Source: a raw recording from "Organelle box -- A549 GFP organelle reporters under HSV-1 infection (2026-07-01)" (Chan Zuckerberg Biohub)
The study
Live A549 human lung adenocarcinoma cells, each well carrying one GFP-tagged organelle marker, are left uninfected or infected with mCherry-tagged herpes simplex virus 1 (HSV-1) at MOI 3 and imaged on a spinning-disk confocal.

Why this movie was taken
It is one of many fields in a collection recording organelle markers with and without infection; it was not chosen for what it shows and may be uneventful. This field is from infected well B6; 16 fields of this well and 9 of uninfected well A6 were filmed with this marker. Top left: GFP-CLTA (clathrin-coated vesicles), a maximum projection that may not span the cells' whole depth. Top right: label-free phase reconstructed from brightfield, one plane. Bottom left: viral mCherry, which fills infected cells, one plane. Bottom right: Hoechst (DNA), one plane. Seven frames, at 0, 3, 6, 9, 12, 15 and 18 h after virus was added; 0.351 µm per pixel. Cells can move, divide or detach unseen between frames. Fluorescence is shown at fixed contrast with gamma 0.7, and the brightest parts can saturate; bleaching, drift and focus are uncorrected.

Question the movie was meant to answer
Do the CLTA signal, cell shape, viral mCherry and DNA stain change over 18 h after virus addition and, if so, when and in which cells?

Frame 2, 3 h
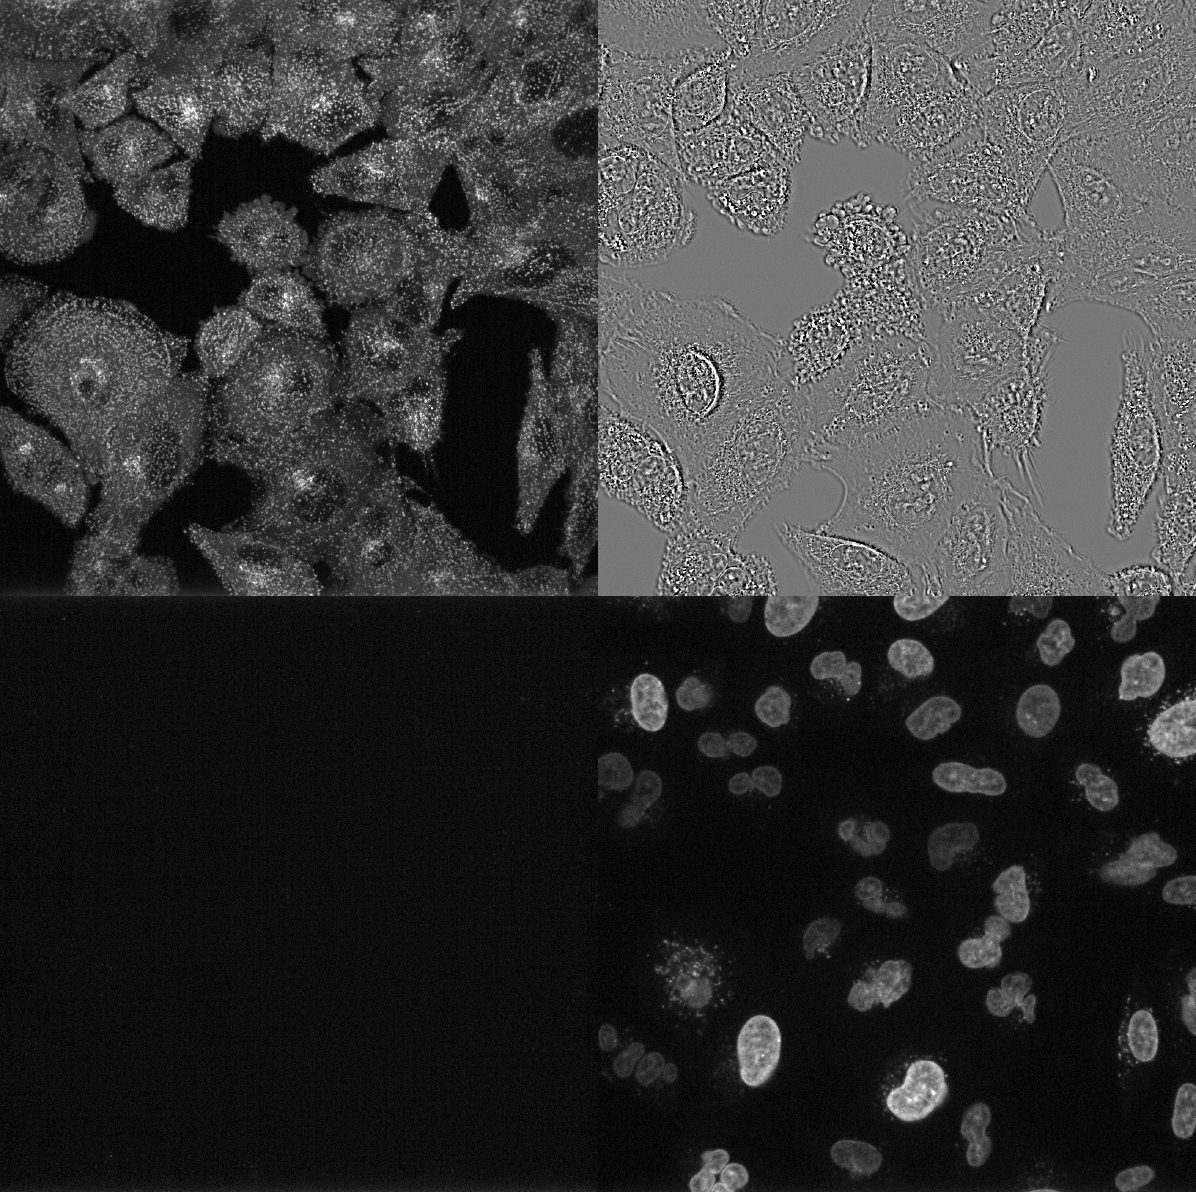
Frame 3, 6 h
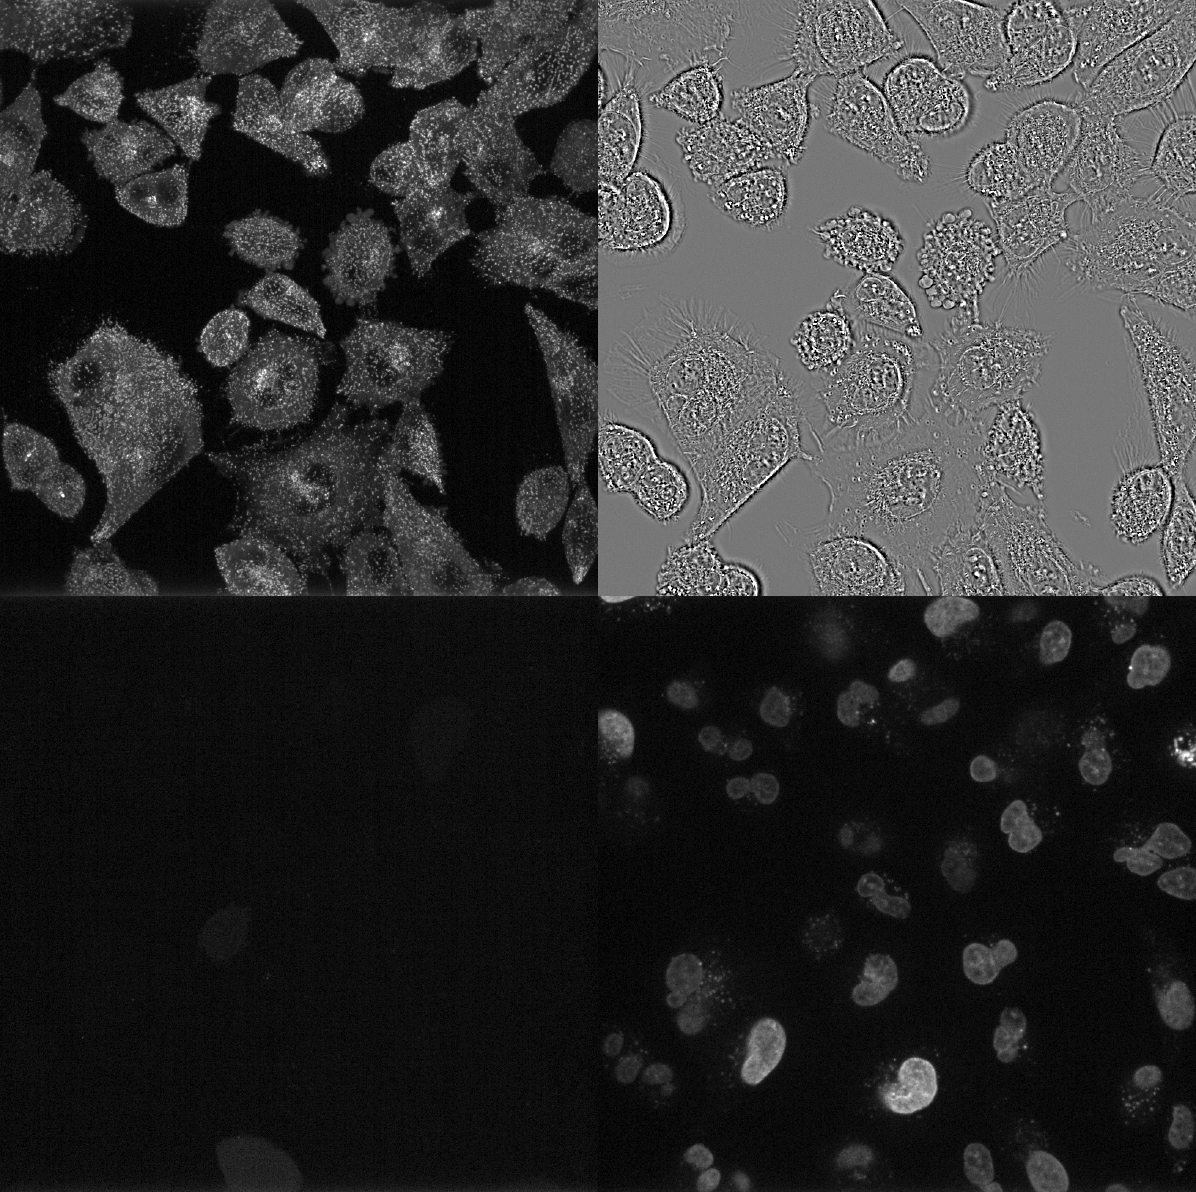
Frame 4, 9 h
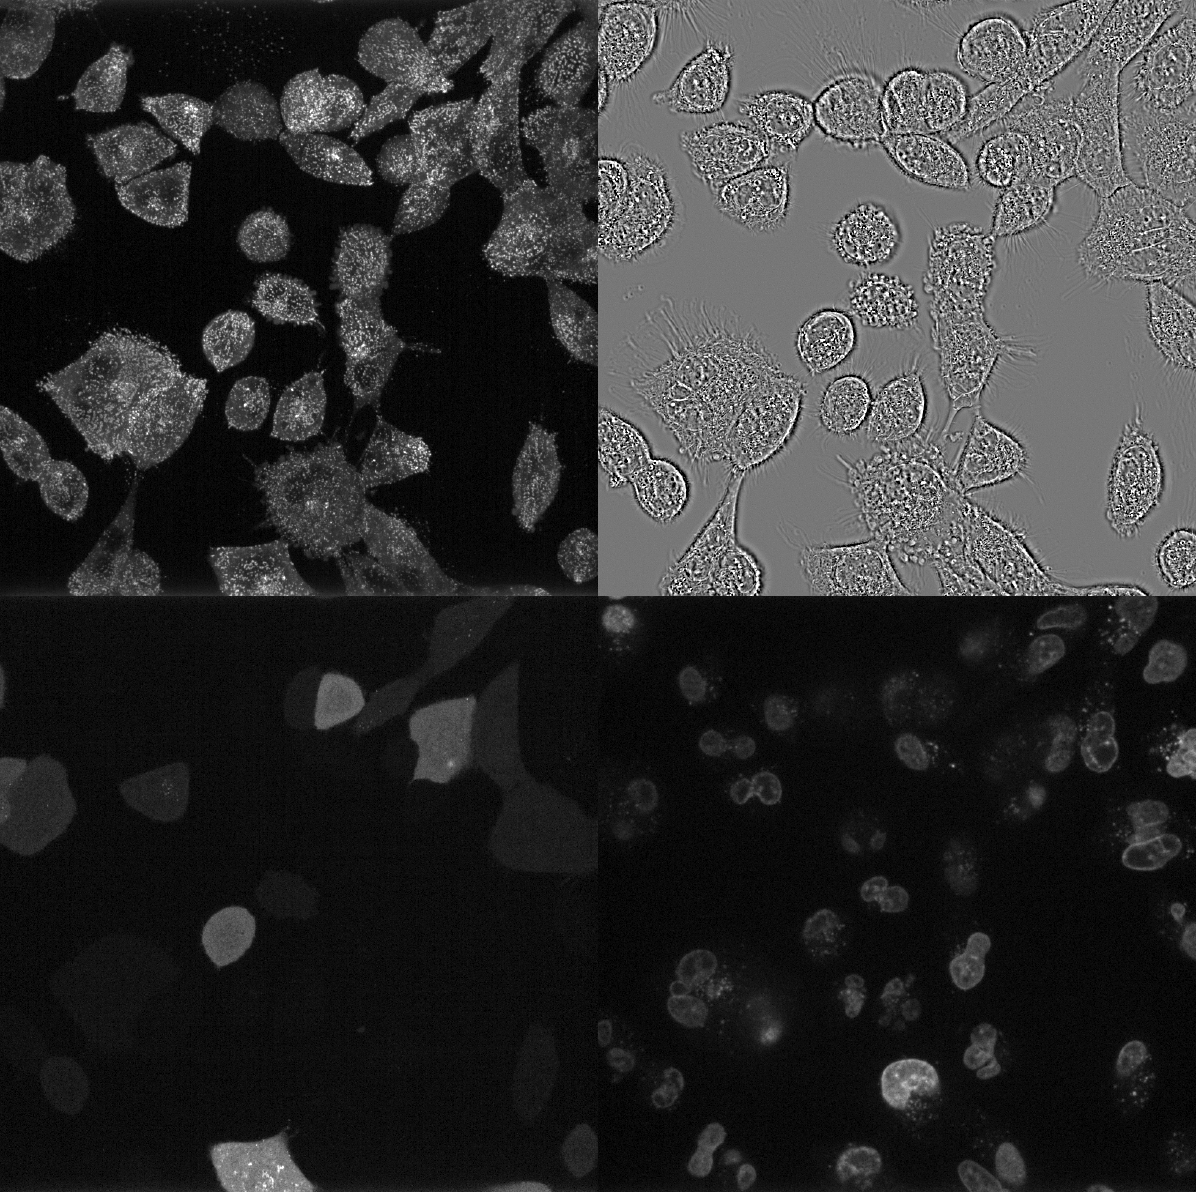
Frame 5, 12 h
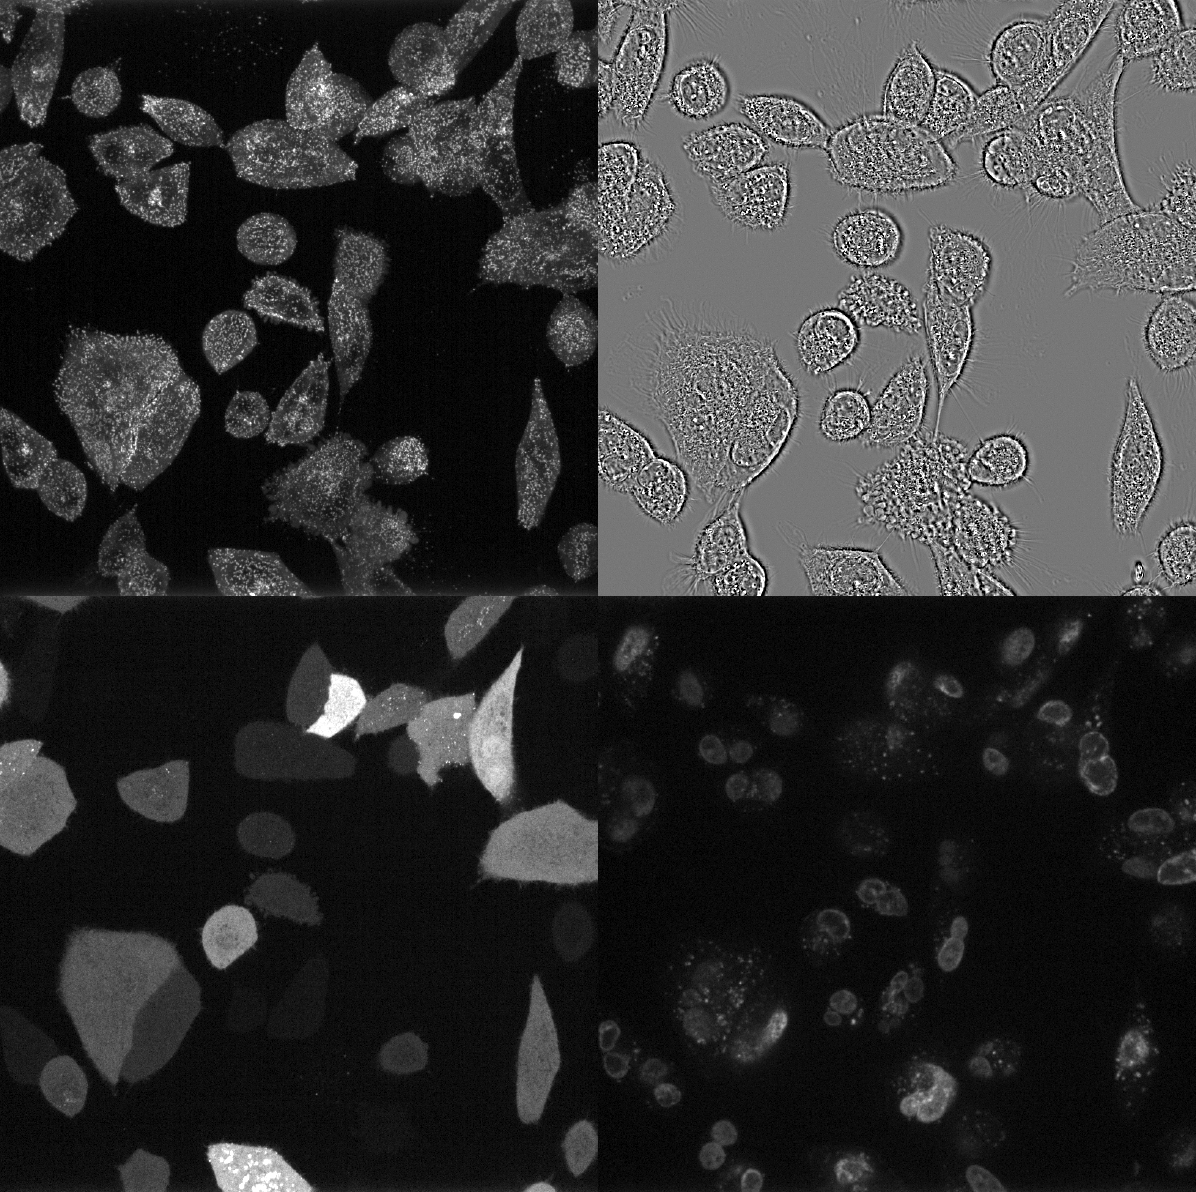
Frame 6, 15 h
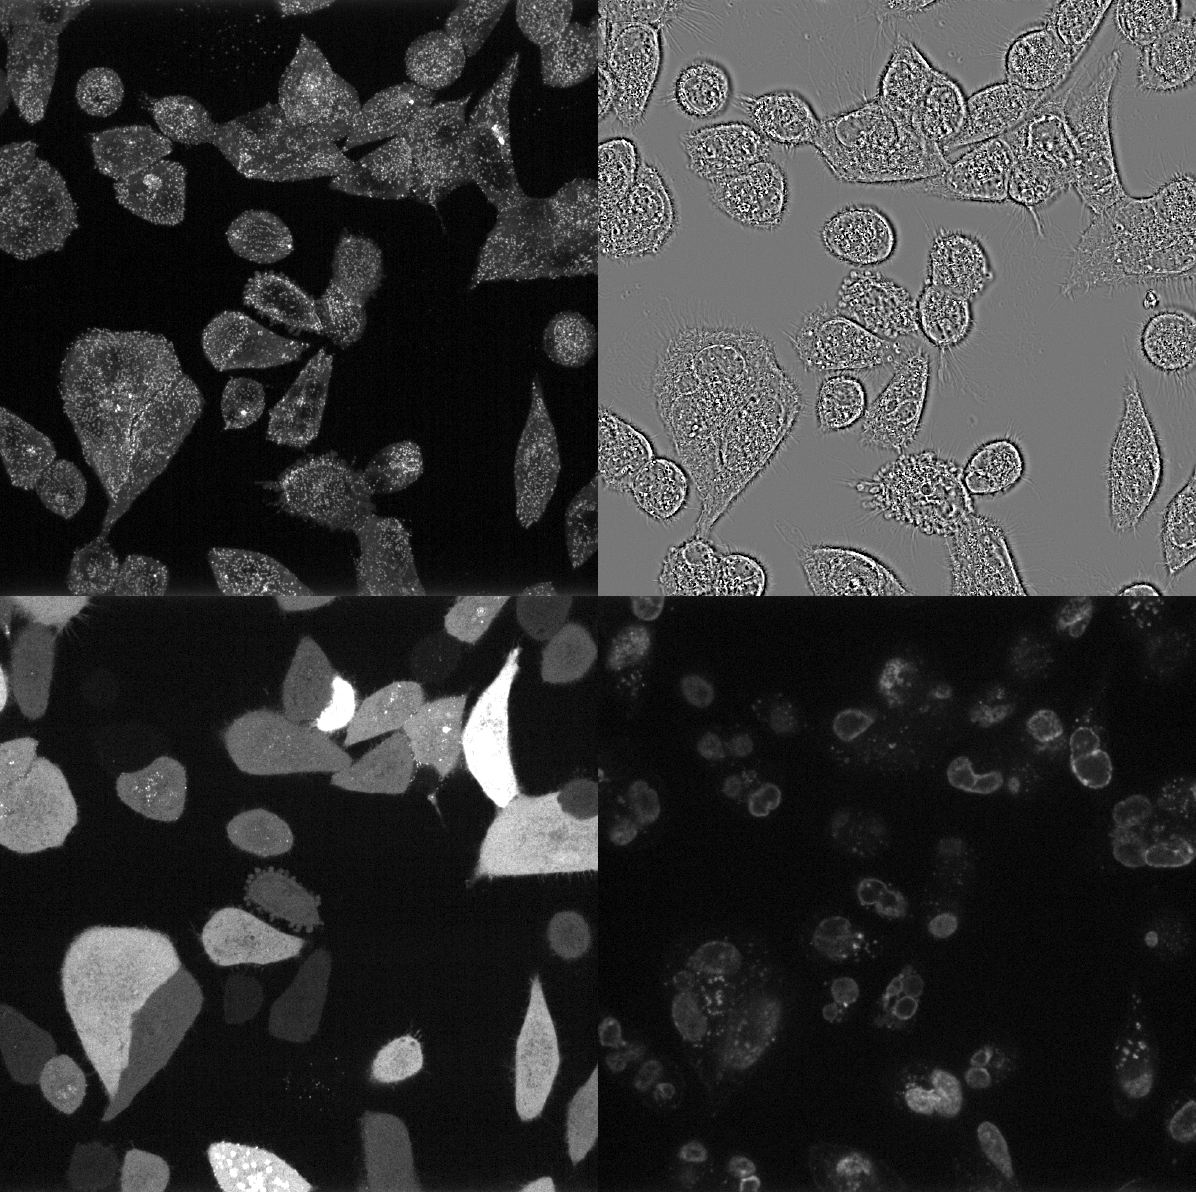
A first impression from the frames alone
Cells contract and bleb before, or without, detectable viral mCherry. Frames: many cells retract by 6 h, when only three are faintly mCherry-positive. The lower-central cell blebs from 9 h with no clear fill until 18 h, and two central-column cells round up while still at background. Notes: uninfected fields spread under the same imaging. Known: HSV-1 rounding and blebbing are usually linked to later infection. Inference: the trigger could be entry or tegument signalling, stalled or abortive infection, an innate response, a soluble factor in the inoculum, or infection below reporter detection. Only one well of each kind was compared.

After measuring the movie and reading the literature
Infected-well cells shrink before viral reporter appears
In three fields of one well given herpes virus, the area covered per lung-cell nucleus had dropped 15-25% between 3 and 6 hours, when only 8 of 102 nuclei showed the virus's red marker; 87 of 93 showed it by 18 hours, and no such drop was seen in three fields of one uninfected well.

Untested first: these files hold no mock-inoculum, inactivated-virus or entry-block control and no immediate-early stain, so the cause of the contraction cannot be tested. Its timing can.

Cells in this infected field contract ahead of the viral reporter. Coverage goes from 84% at 3 h to 68% at 6 h, 56% at 9 h, and settles near 51%; a phase-only mask agrees. Area per Hoechst object drops 25%, 15% and 17% between 3 and 6 h in three infected fields, against -7%, +6% and +9% in three uninfected ones. At 6 h only 8 of 102 infected-well objects pass the mCherry threshold; at 18 h, 87 of 93 do. It returns none in any uninfected frame. There is one well per condition, the record does not describe a mock treatment, and infected-well cells were more textured at 0 h.

Of seven cells followed by eye in the main field, six contract, round or bleb before or without diffuse mCherry and one turns positive in the same frame. The lower-central cell blebs at 9 h and fills clearly at 18 h. Since most objects later light up, the simplest reading, inferred, is ordinary early cytopathic effect with a reporter delay, an outcome the first reader listed as refuting. Dim sub-threshold mCherry at 6 h is not excluded: the upper tail already rises in two fields.

Six of 93 objects remain negative at 18 h. Shrinkage is measured in two: 744 to 368 um2 and 1863 to 887 um2; the others are contracted or blebbing by eye. Six of 93 is near the 5% expected to escape infection at MOI 3, so stalled infection and bystander response both fit. A nuclear-rim measure did not separate them.

Could processing make this? GFP is a maximum projection, but single-plane phase shows the same loss. mCherry is one plane and could miss a raised cell, though rounded neighbours fill brightly. Gamma and eight-bit display limit dim signals; mean background stays above the black point, so clipping is not the cause of the negatives. Three-hour frames blur the order within a cell.

The nearest paper opened places HSV-1 cytopathic effect from 8-10 h in HeLa with a GFP virus. Rounding is classical, and abortive reporter-negative cells are known. What is left is an earlier contraction in A549, ordered against the reporter, plus a handful of unexplained negative cells.

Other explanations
1. Soluble factor, inoculum toxicity or medium change: about 10% as main cause. For: contraction looks nearly field-wide by eye; 6/93 negatives is close to the 5% that Poisson predicts uninfected at MOI 3 (inference), and no broadly spread negative cell was obvious. Against: in two of three fields onset is after 3 h. Mock treatment of A6 is not stated.
2. Entry, tegument or abortive infection without reporter expression: about 45% for the six persistent negatives, about 5-10% as general trigger. For: the two measured shrinking negatives. Against: 87/93 express later; no capsid or viral protein was imaged.
3. Single-plane mCherry missing out-of-focus cells: about 5%. Rounded neighbours fill brightly and Hoechst of several negatives is visible in its one plane, but planes are not stated to be identical.
4. Phototoxicity, drift, bleaching: <5%; A6 under the same imaging does not contract, and the phase mask agrees with GFP.
5. Well-specific handling or health: about 10%. B6 phase texture is already higher at 0 h (27-31 versus 19-23 units) and cells in the central column bleb at 0 h.

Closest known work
Nearest: PMC6249643 (opened, passages read): HSV-1-GFP with a CMV-promoter reporter, HeLa, MOI 10, live label-free imaging; cytopathic effect from 8-10 h, surface roughening 16 h. Same: live morphology change in HSV-1 reporter infection. Differs: HSV-1 time points jump 0 to 8 h and I found no single-cell order of contraction and reporter. Left as new here: contraction measurable by 6 h in A549 ahead of the reporter, and six objects that stay negative.
PMC10317221 (opened, passages read): rounding and loss of contacts are classical; a VP22-null virus with late translational shutoff does not cause them in fibroblasts. That sits awkwardly with contraction by 6 h.
PMC6570482 (opened, passages read): abortively infected ICP4-reporter-negative minority in fibroblasts; no contraction in passages read.
PMC2882321 (opened, passages read): ICP0 moves to cytoplasm in the early phase and, by title, dismantles microtubules; possible mechanism, untested here.
Not opened, abstract opening only: PMC4621119 (HSV-infected cells signal to uninfected cells; DNA synthesis readout), PMC5425256 (vaccinia F11 contraction from 2 h), PMC5138200 (HSV-1 fluorescent recombinants).

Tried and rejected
Measurements that went against or failed to support the reading: (a) a cruder mCherry count put only 22/36, 15/27 and 13/24 Hoechst objects below 0.8 units at 6 h; it used medians of quantised grey levels and was replaced by means, but dim sub-threshold signal at 6 h is not excluded: p90 rises from 0.60 to 0.85 in B6_8 and 0.46 to 1.44 in B6_10, and cell area above 0.5 units rises in both (A6_1 also drifts up over time). (b) At 9 h the B6_6 median is 0.94, so the 1.5 cut-off misses dim positives and 16/39 is a lower bound. (c) One of seven followed cells turned positive in the frame it contracted. (d) A6_1 area per object also fell 7% from 3 to 6 h and ends lower at 18 h than at 0 h (1343 to 1139 um2) as nuclei increase, so A6 coverage is partly proliferation. (e) Texture and blebbing in B6 at 0 h. (f) Hoechst rim/centre index: negatives in B6_6 (0.85, 0.90) and B6_10 (0.93) lack a rim, those in B6_8 score 1.03-1.64, uninfected fields about 1.0; it does not discriminate. (g) Perinuclear CLTA index: no clear difference. (h) Total Hoechst falls faster in B6 but is confounded by single-plane focus.
Areas in a check mostly leaked into neighbours and were discarded except the upper central cell. Not done: linking every cell, counting contracted cells at 6 h, five-minute sampling. Ten literature searches; absence in print is weak evidence.

